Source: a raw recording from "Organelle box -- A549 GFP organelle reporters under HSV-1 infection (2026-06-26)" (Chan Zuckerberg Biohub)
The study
Live A549 human lung adenocarcinoma cells, each well carrying one GFP-tagged organelle marker, are left uninfected or given mCherry-tagged herpes simplex virus 1 (HSV-1) at MOI 3 and imaged on a spinning-disk confocal every 3 h.

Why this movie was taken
It is one of many fields in a collection pairing organelle reporters with infection; nobody chose it for what it shows. This field is from infected well C2; uninfected controls with the same marker are in well A2. Top left: GFP-tagged H2BC21 (chromatin), the archive's maximum projection, which may not span the whole cell depth. Top right: label-free phase reconstructed from brightfield, one plane. Bottom left: the virus's mCherry, which fills infected cells, one plane. Bottom right: Hoechst (DNA), one plane. There are only 7 frames, at 0, 3, 6, 9, 12, 15 and 18 h after virus was added; 0.352 µm per pixel. Cells can move, divide or detach unseen between frames. Fluorescence has gamma 0.7 and fixed contrast, and the brightest parts can saturate. Bleaching, drift and focus are not corrected.

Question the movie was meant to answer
None is stated for this field; in general, do chromatin, DNA staining, cell form and viral mCherry signal change after virus is added, and if so when and in which cells?

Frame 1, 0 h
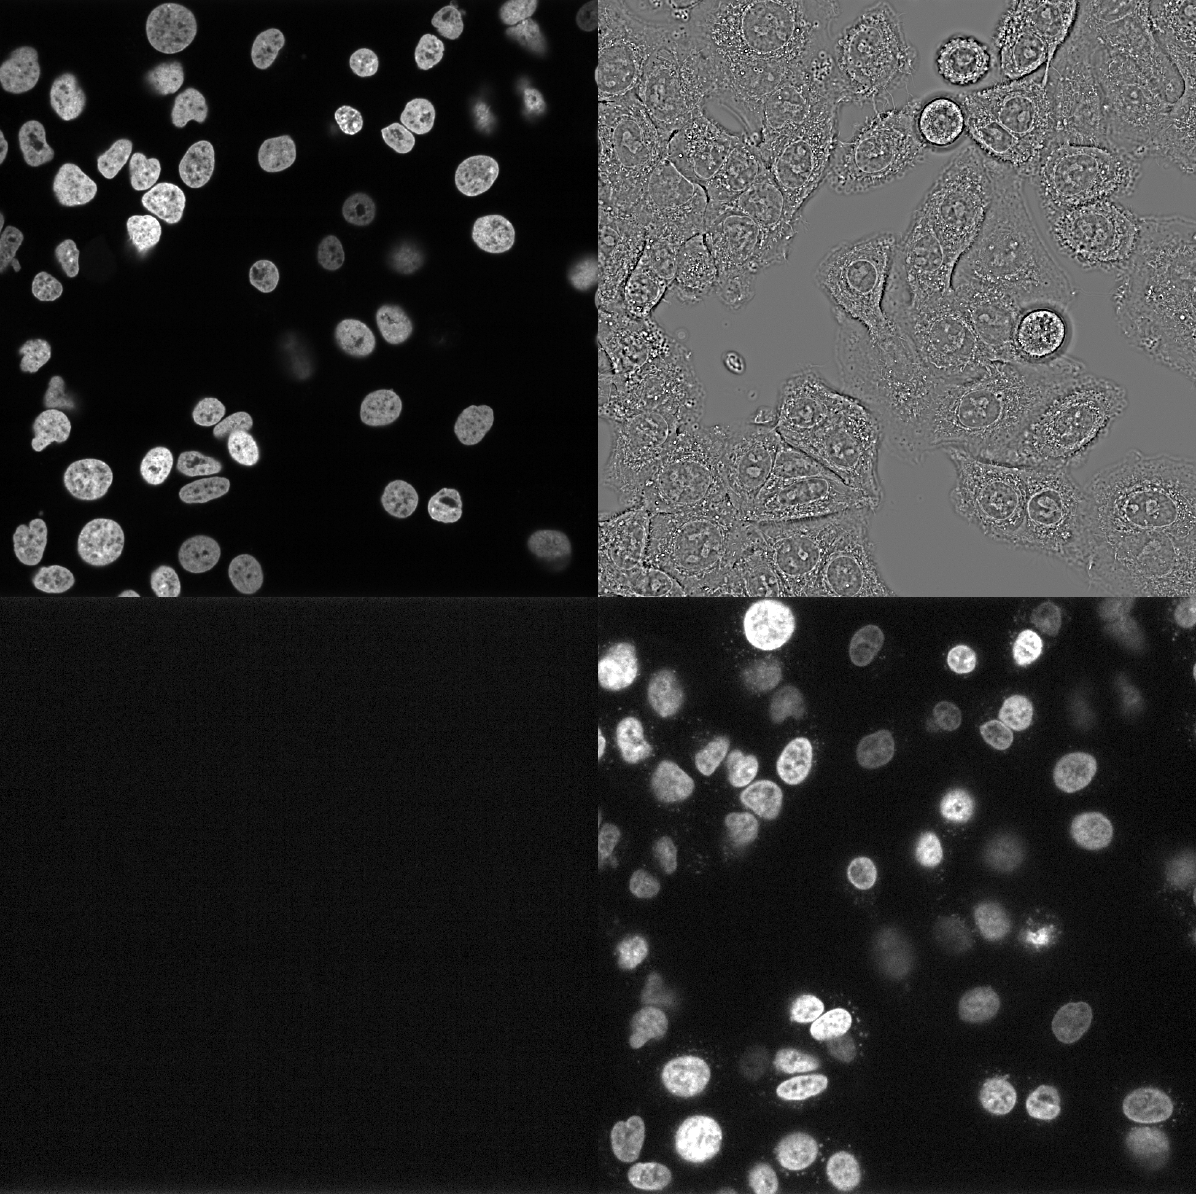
These A549 cells are lung adenocarcinoma cells growing as flat epithelial islands with bare substrate between them. H2BC21-GFP, a histone H2B, is built into nucleosomes and so reports how chromatin is packed, while Hoechst independently reports DNA. From other work, HSV-1 capsids dock at nuclear pores and release their genome into the nucleus, where viral genes are expressed in sequence and replication compartments grow, pressing host chromatin toward the nuclear edge. The experiment asks when, and in which cells, that takeover shows.

At 0 h the cells give no sign of it. Viral mCherry is at background everywhere, as expected before incoming genomes have had time to be expressed; it cannot show which cells virus has already reached. Most nuclei are smooth ovals filled with finely textured chromatin, and the H2B-free holes probably are nucleoli, which phase also shows as dense bodies. Some nuclei are strong in Hoechst but weak in H2B-GFP, so reporter level probably varies between cells rather than tracking DNA content alone.

A few cells are already rounded. One has clumped chromatin, and another has ragged, bright Hoechst with almost no H2B-GFP; these could be entering mitosis or dying. Rounding alone therefore cannot later be taken as proof of infection.

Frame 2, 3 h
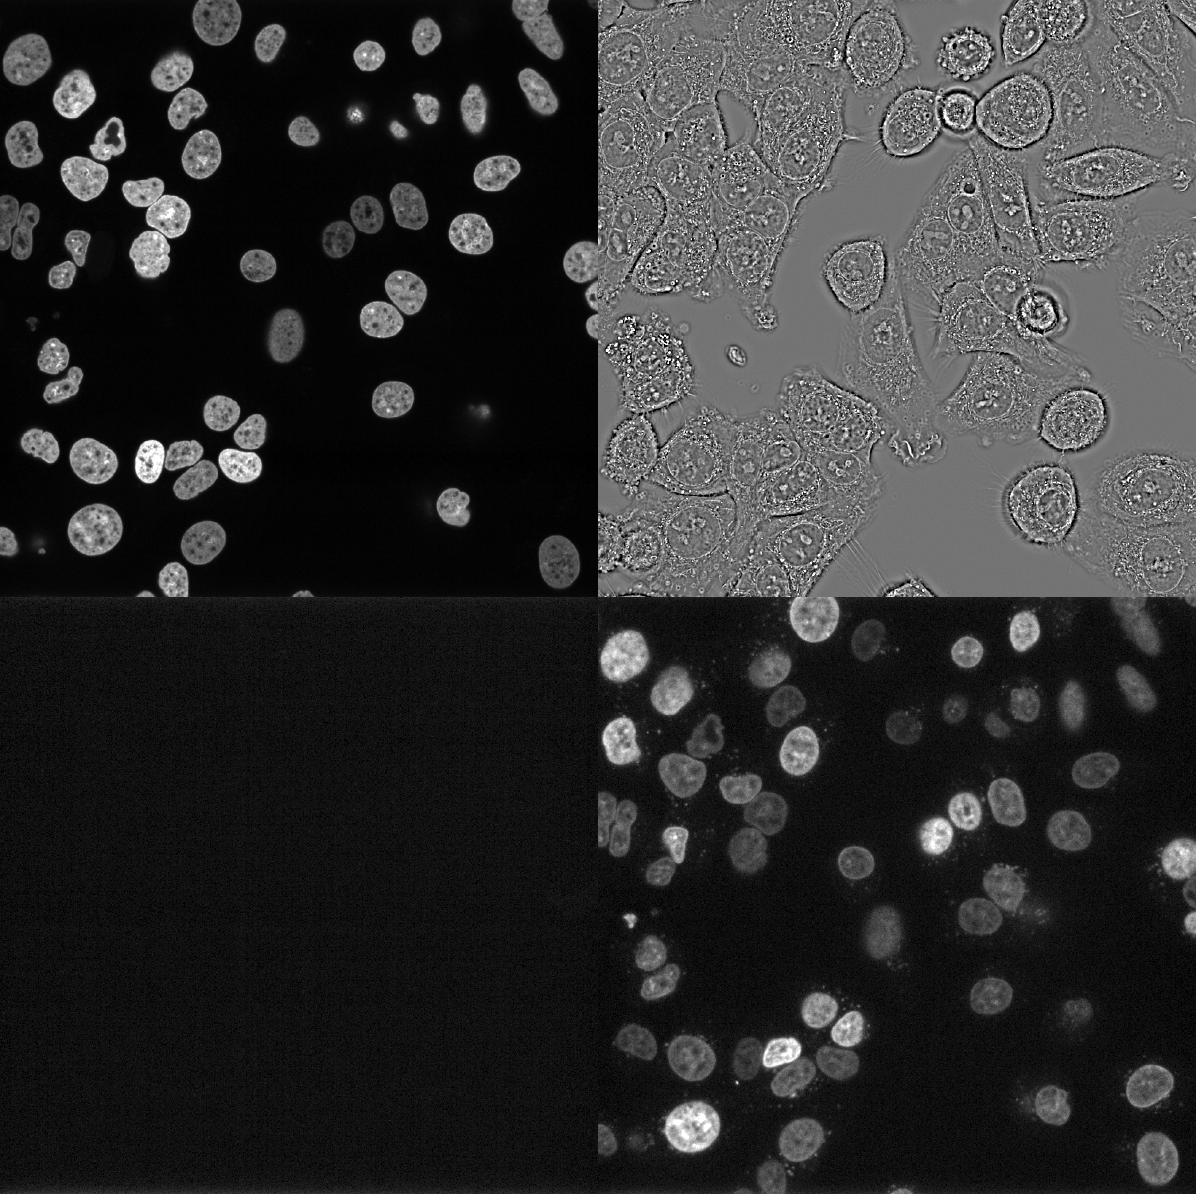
Several cells are losing their spread, attached form before any viral mCherry is detectable. At the island edges and in the sparse centre they pull in and round up, some leaving thin retraction fibres, and gaps open between former neighbours. Several keep intact interphase nuclei in H2B-GFP, so mitosis does not explain them. In two uninfected fields the cells stay flat over these 3 h, the one clearly rounded cell is in mitosis, and bare substrate shrinks rather than grows. The rounding therefore goes with virus addition, probably through early effects on adhesion and the cytoskeleton, since reporter expression can lag behind entry.

Chromatin is not broadly reorganised: most nuclei remain textured ovals. One nucleus now surrounds a large hole lacking both H2B and Hoechst. It could be an early replication compartment, but a similar hole existed elsewhere at 0 h and uninfected nuclei occasionally show one, so the hole alone does not decide. Hoechst dims by about 30% without matching H2B loss; uninfected nuclei lose 22-30%, so this is dye loss or bleaching rather than DNA loss. The clumped rounded cell has shrunk without visibly dividing, which favours death. The other has lost its bright Hoechst mass from the imaged plane, and its fate is unclear.

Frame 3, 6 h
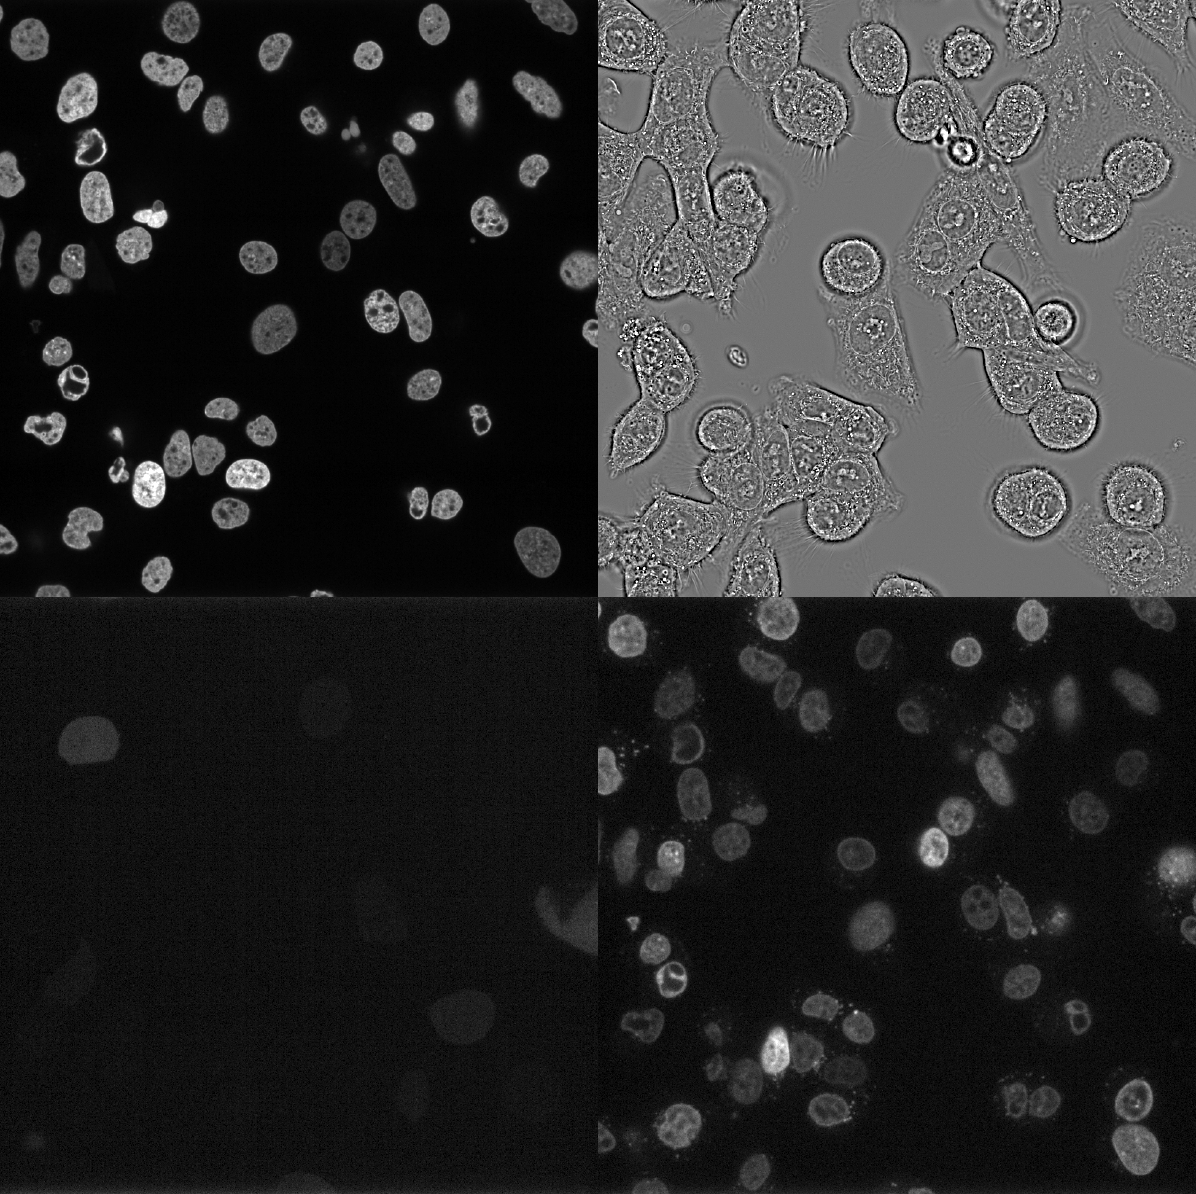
Viral gene expression has become detectable in a minority of cells, and in several of them chromatin is being pushed aside. Weak mCherry now fills individual cells. One of the brightest holds a nucleus reduced to an H2B rim around a large hollow, probably the nucleus that already had a hole at 3 h; a fainter rounded cell holds a two-chambered nucleus. Hoechst follows these rims, so DNA and histone are displaced together. Expanding replication compartments probably explain this: in other cell types they merge and push Hoechst- or H2B-labelled chromatin to the edge from about 4 h to after 7.5 h (PMC6832731), and histones are excluded from them (PMC2374905). Cytoplasm indenting the nucleus is the alternative.

Rounding has spread further than detectable mCherry, breaking the islands into rounded cells and strands; bare substrate now covers about a third of the field, while it keeps shrinking in uninfected fields. A few nuclei are now small, lobed H2B clumps, which could mean condensation before death or distortion in a contracting cell. Most others keep interphase texture, so the infection is advancing unevenly. Nuclear Hoechst has fallen to about 40% of its start, against 64-70% in uninfected fields, so infection probably adds to dye loss.

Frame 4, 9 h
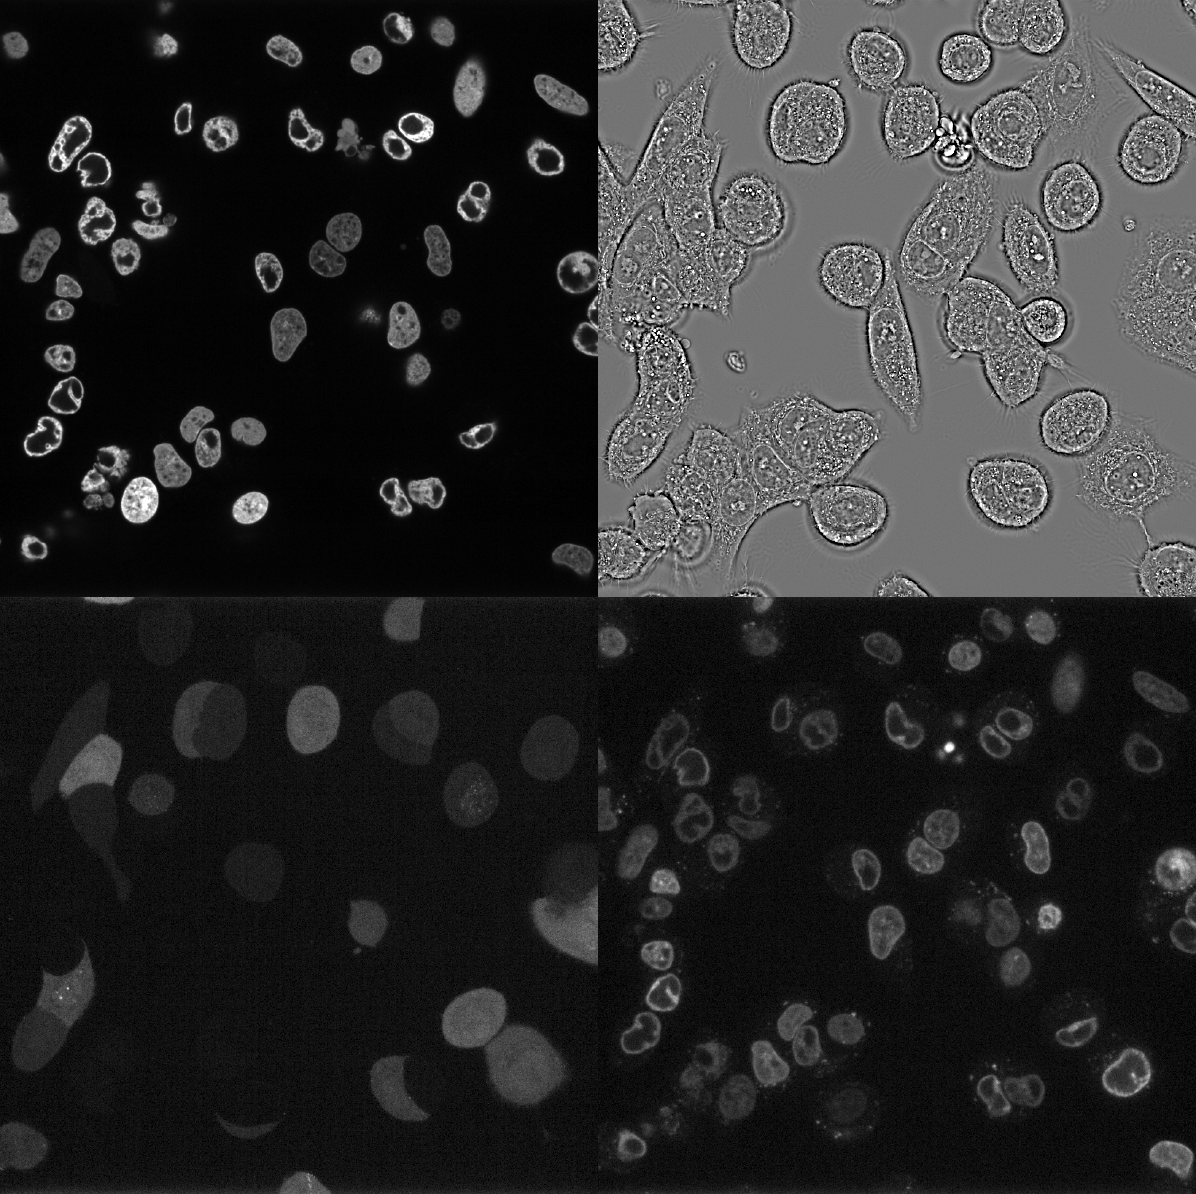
HSV-1 gene expression has spread from a minority to much of the field, and nuclear takeover largely follows it. Of 34 well-separated nuclei, about half lie in mCherry-positive cells and 11 of those are hollow, with H2B thinned to a rim or thin septa around one or more cavities; none of the 18 mCherry-negative nuclei passes the same test, nor does any uninfected nucleus. Several hollow nuclei were still textured ovals at 6 h; one with several small holes is now two-chambered. Replication compartments enlarging and merging probably drive this, although no viral DNA or replication protein is labelled. A strongly infected cell without detectable H2B-GFP shows the same hollow Hoechst rim, so the reporter is not causing it.

That cell had rounded by 6 h and has now flattened again as its mCherry rises, so rounding is reversible and does not track viral expression. Most mCherry-negative cells in the remaining islands keep textured chromatin, suggesting later or less productive infection.

One nucleus already clumped and lobed at 6 h now has cavities and lies in an mCherry-positive cell, so infection may explain its shape. A few positive cells show the first compact mCherry foci. Elsewhere, a refractile body has become a blebbed cluster with an intense Hoechst spot, consistent with cell death.

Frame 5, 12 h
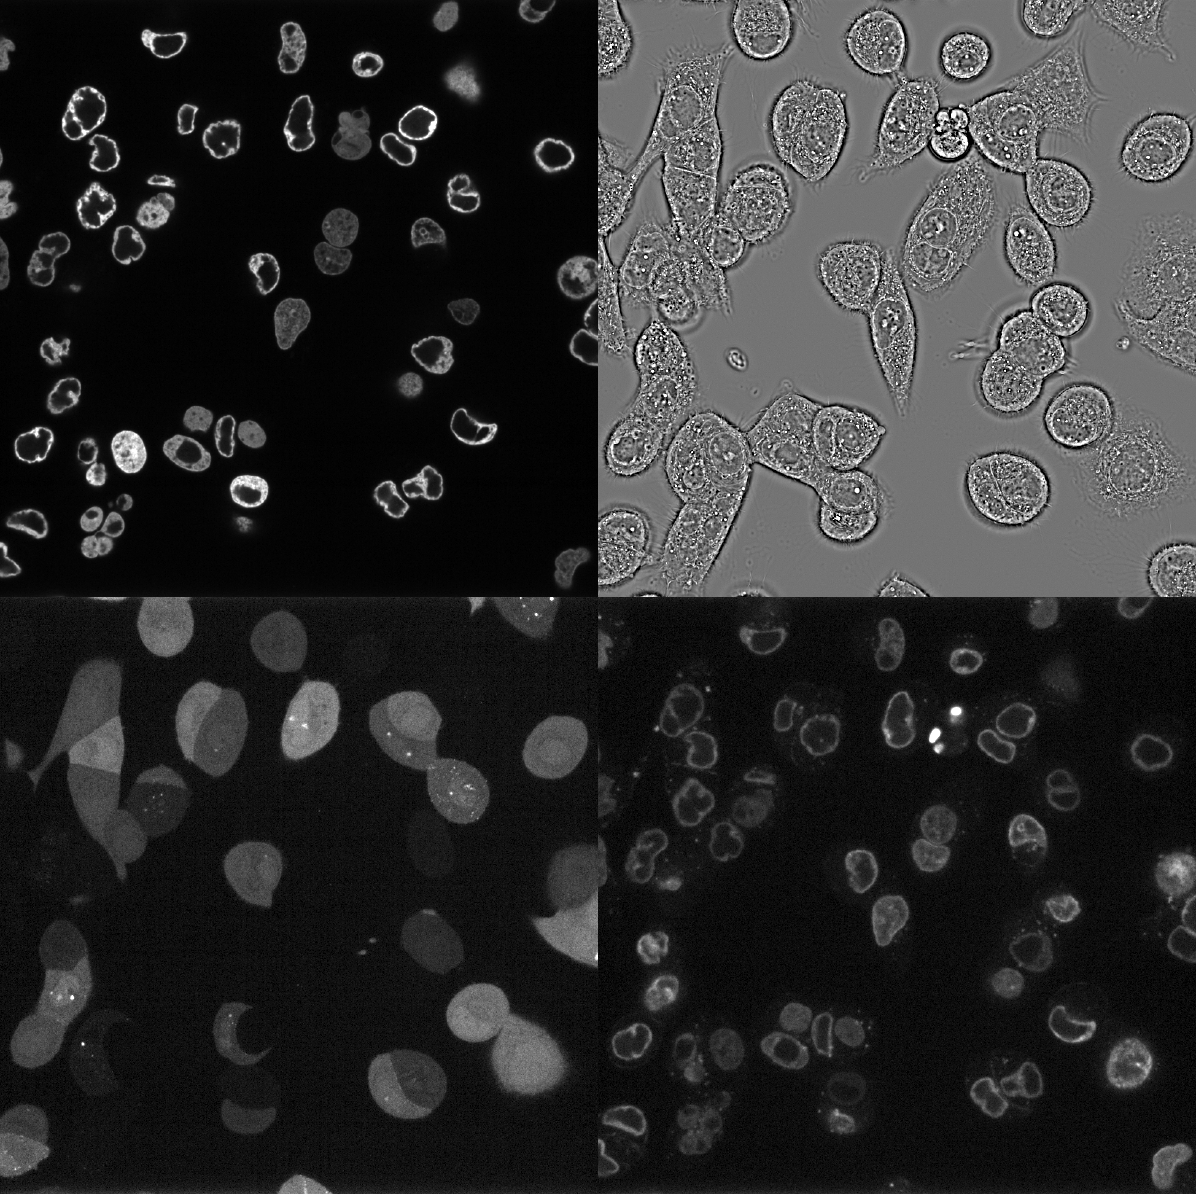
HSV-1 gene expression has strengthened in most cells that were already mCherry-positive at 9 h, and chromatin displacement is now the common state, in a little over half of the measurable nuclei. These have lost their interior texture and show only a thin H2B rim, matched by Hoechst; their outlines have not grown, so chromatin is being redistributed within them. mCherry is typically about 1.25 times brighter inside the cavities than in the surrounding cytoplasm. This argues against cytoplasm indenting the nucleus and suits replication compartments open to nuclear protein, though none is labelled.

Cavities can form before much mCherry is detectable. In the lower island, a nucleus textured at 9 h now surrounds a large hole without clear mCherry, and a strongly H2B-positive nucleus hollowed in a dim cell. The 9 h idea of later infection fits these cells. Others, including the central nuclear pair and the spindle-shaped cell, remain textured, spread and mCherry-negative.

More positive cells now carry compact mCherry foci, perhaps aggregated or vesicle-trapped reporter; their identity is unknown. The mCherry-negative blebbed cluster now holds several intense Hoechst bodies while H2B spreads diffusely through its lobes, strengthening the case for death with DNA fragmentation.

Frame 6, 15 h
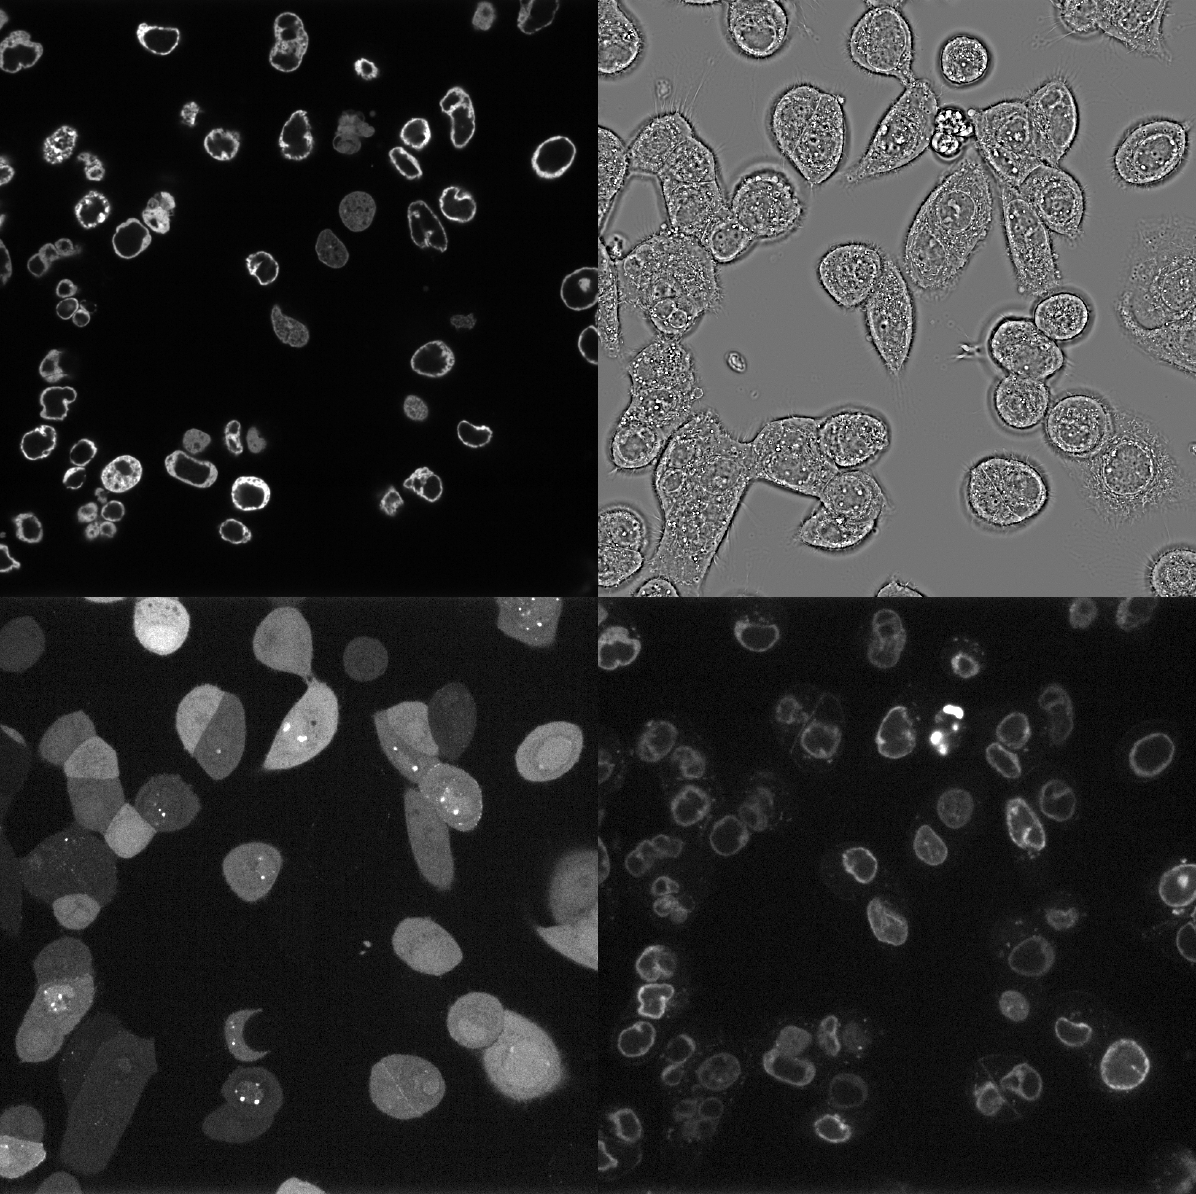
HSV-1 gene expression has reached several late cells, and their chromatin has hollowed in the same interval. Beside the right-hand group, a barely mCherry-positive cell whose nucleus was still largely textured has become strongly positive, with H2B at a rim. Its spread neighbour has contracted, gained weak mCherry and acquired a hollow nucleus, whose earlier H2B was too blurred to time. In the lower island, one evenly and newly mCherry-labelled outline encloses a nucleus filling with holes and a lobed one whose lobes are hollowing separately, as if each held its own replication compartments; the two nuclei may share a cytoplasm or lie in abutting cells. A patch of brighter mCherry sits on the largest hole of the first, so viral reporter is entering the space that chromatin leaves. Another cavity there has enlarged without clear mCherry, so the reporter misses or lags some changes.

A few nuclei have shrunk or crumpled, but strongly positive cells retain mCherry, so most membranes remain sealed. Foci have enlarged, perhaps by fusion or accumulation. More infected cells now taper or flatten, supporting the view that rounding is partly reversible. The central pair and spindle-shaped cell still resist visible takeover.

